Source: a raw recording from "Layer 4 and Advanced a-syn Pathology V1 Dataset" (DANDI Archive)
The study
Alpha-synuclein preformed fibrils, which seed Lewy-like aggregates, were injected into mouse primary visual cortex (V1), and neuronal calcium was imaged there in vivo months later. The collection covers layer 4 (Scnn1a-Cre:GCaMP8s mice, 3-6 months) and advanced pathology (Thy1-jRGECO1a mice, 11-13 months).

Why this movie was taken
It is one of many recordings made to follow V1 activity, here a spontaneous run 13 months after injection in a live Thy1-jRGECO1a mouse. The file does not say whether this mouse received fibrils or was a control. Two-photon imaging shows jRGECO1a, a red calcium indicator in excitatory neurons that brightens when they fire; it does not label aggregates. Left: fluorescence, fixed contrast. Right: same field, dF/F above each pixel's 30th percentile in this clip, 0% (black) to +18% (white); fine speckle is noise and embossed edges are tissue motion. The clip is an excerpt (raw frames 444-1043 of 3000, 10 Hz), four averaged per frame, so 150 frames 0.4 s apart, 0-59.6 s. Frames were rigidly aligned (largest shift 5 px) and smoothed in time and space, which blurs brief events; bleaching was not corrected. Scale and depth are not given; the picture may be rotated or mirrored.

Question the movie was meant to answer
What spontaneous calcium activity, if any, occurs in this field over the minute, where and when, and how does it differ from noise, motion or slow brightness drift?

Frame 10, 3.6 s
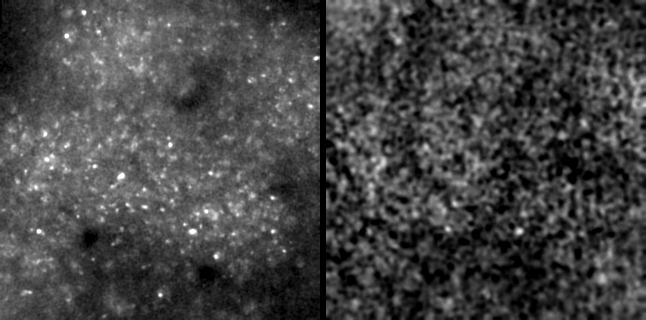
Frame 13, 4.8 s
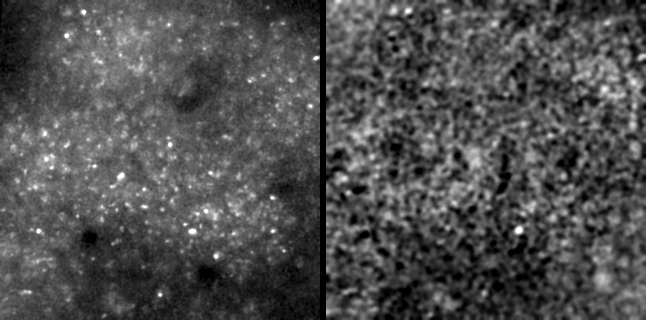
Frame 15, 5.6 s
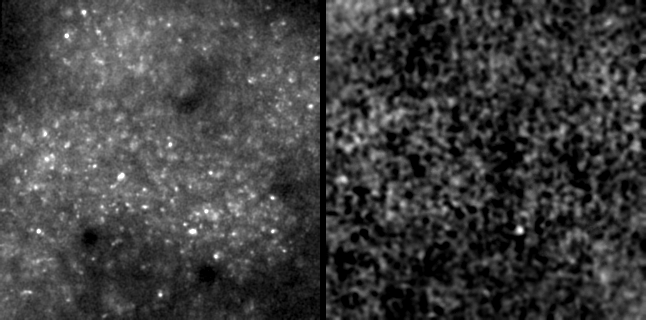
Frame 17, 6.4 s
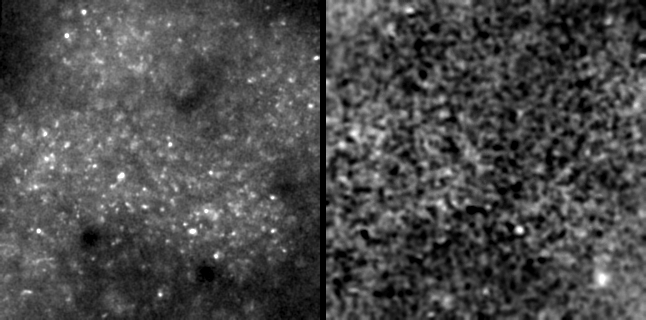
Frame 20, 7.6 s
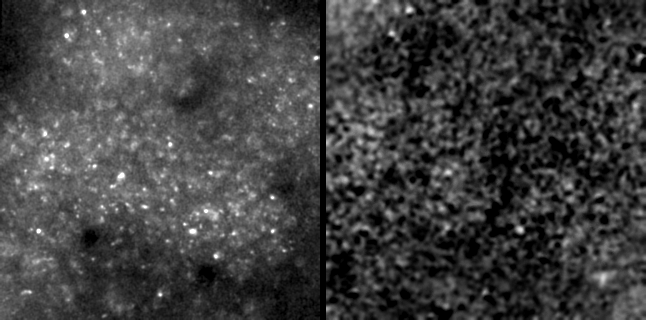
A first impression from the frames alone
One lower-right cell or neurite cluster fires a bout of repeated calcium transients, then is silent. The patch brightens at the same place at 1.2, 2.8, 5.2, 6.8 and 13.6 s, and probably at 12.0 s. It has no bright punctum beneath it, and it returns toward baseline each time. Its largest peak is about 28% above its quiet level. Everything else soma-sized in the field is silent or within noise. Such sparse, clustered firing in an otherwise quiet field is the clearest biological event in the clip. It could be one bursting neuron in a weakly active network, or the only active cell near the focal plane. Treatment is unknown, so no link to pathology can be made.

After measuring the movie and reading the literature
One faint cell-sized spot brightens, then fades
In an otherwise quiet minute of mouse visual cortex, one faint cell-sized spot stayed raised for about eight seconds, was raised again a few seconds later, then faded, as ordinary sparse activity of a single neuron would look.

Limits first: the tests the first reader asked for, the unsmoothed 10 Hz trace over all 3,000 frames and a z-stack, could not be run. Whether bouts recur, and whether the patch is a soma, stay unknown.

Most of this minute of visual cortex is quiet. One place is not: a round patch in dim neuropil at the lower right with nothing bright beneath it at rest. It outranks all 4,646 far sites in 22 of 22 frames from 0 to 8.4 s and in 8 of 10 from 12.0 to 15.6 s; its mean early rise is 10.3%, against at most 3.3% elsewhere. The peak is 19-41% depending on method. The supplied right panel, which saturates and damps dim tissue, supports this less well: 7 of 22 early frames and 0 of 10 later ones.

It is unlikely to be motion or drift. Shifts at the events stay within 0.4 px and fast changes elsewhere do not predict it (blocked R2 -0.03, positive control 0.36). An earlier fit gave 0.73 and the trace follows field brightness at 0.69, but this is mostly shared slow dimming: after high-passing it is 0.21. Neighbouring tissue shows at most 2.2% early elevation, and nearby resting objects keep their contrast within about 4%.

The reader's time course needs correcting. Only 3 of 6 listed events (1.2, 6.8, 13.6 s) are separate peaks beyond the null. The patch is already raised at the first frame and does not return to baseline between 0 and 8.4 s; averaging and smoothing could merge a train of transients into this plateau. Weak rises continue to 24.4 s. After 26.4 s nothing exceeds z 2.6, although injected 8% transients were recovered in 215 of 215 regions, so this is real quiet down to about 6-8%, for this excerpt.

The best explanation, at about 80%, is one sparsely active neuron, perhaps out of focus. Its footprint radius matches 23 of 31 listed active sites in other movies, and 10 of those also have little resting contrast. Sites of this kind occur in 4 of 5 other movies; this cell was re-found in 0 of 5. Soma identity and spiking are inferred.

The record reports no result, and no source paper was found. Cell-level transients in V1 are what this indicator mouse was built to show (PMC6181368). Population hyperactivity after fibrils is reported in another area (PMC8643497); one cell in a mouse of unknown treatment cannot bear on it. The event is real, ordinary and limited to one site.

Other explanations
1. In-plane motion or focus: about 3%. Residual shift at the six events is at most 0.4 px; over frames 1-40 correlations are 0.08 (dy), 0.06 (dx), 0.27 (shift size), -0.07 (focus); dy over the whole clip 0.22. A shuffled-fold fit from the rest of the field gave R2 0.73, against this reading, but its folds leak slow drift; the blocked high-passed version gave -0.03.
2. Bleaching or slow dimming (field falls 7.6%): contributes to the raw early-late difference. It explains the correlations of 0.63-0.69 with far sites, which fall to -0.04 to 0.19 after high-passing. It cannot make the patch: 352 neighbours show at most 2.2% early elevation.
3. Axial drift ended the bout: about 7% for a contribution. Four resting objects nearby keep their contrast within about 4% across the minute, but a cell far out of focus could still fade without them changing.
4. Neurite tangle, dendrite cut across, or several cells: about 10%. The site 35 px above did not covary (fast correlation 0.02).
5. Autofluorescent or blood-borne object: under 2%; a fixed place with repeated peaks.
6. Alpha-synuclein-linked hyperactivity: not testable, treatment unknown.

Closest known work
PMC6181368 (opened in passages), the nearest: makes Thy1-jRGECO1a mice and images V1 with two-photon. Same: indicator, promoter, area, cell-level transients; it says jRGECO1a accumulates in lysosomes, a likely reading of the fixed puncta here. Differs: anaesthetised mice, grating responses, half-decay 110-180 ms, faster than these smoothed 0.4 s frames resolve. Left as new: nothing but this one example.
PMC8643497 (opened in passages): layer 2/3 somatosensory cortex nine months after striatal fibrils; spontaneous transient frequency raised at population level. Differs: area, injection site, controls. One cell of unknown treatment bears on it neither way.
PMC8376248 (not opened; abstract): fewer than half of layer 2/3 visual-cortex neurons stayed active across any two sessions; a longer time scale.

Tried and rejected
Prominence-based peak counting on 5 px ratios: 1,130 of 1,215 null ROIs also had a peak above 6%, so replaced by ranking against other sites. Shuffled-fold prediction, R2 0.73: leaks drift; replaced by blocked prediction. Second active cell at (277, 244): one frame, z 3.5, not claimed. Flashing punctum near (231, 193): did not covary (0.12). Re-finding the cell in other runs: failed, 0 of 5. Averaging and excerpting: four-frame averaging plus 1-2-1 smoothing merges nearby transients, so it could turn a train of separate events into the apparent 8 s plateau; null traces have lag-1 correlation of 0.58, so neighbouring frames are not independent. The excerpt cuts off the onset, and its end limits 'then quiet' to this minute. Neither would place a rise at one site only.

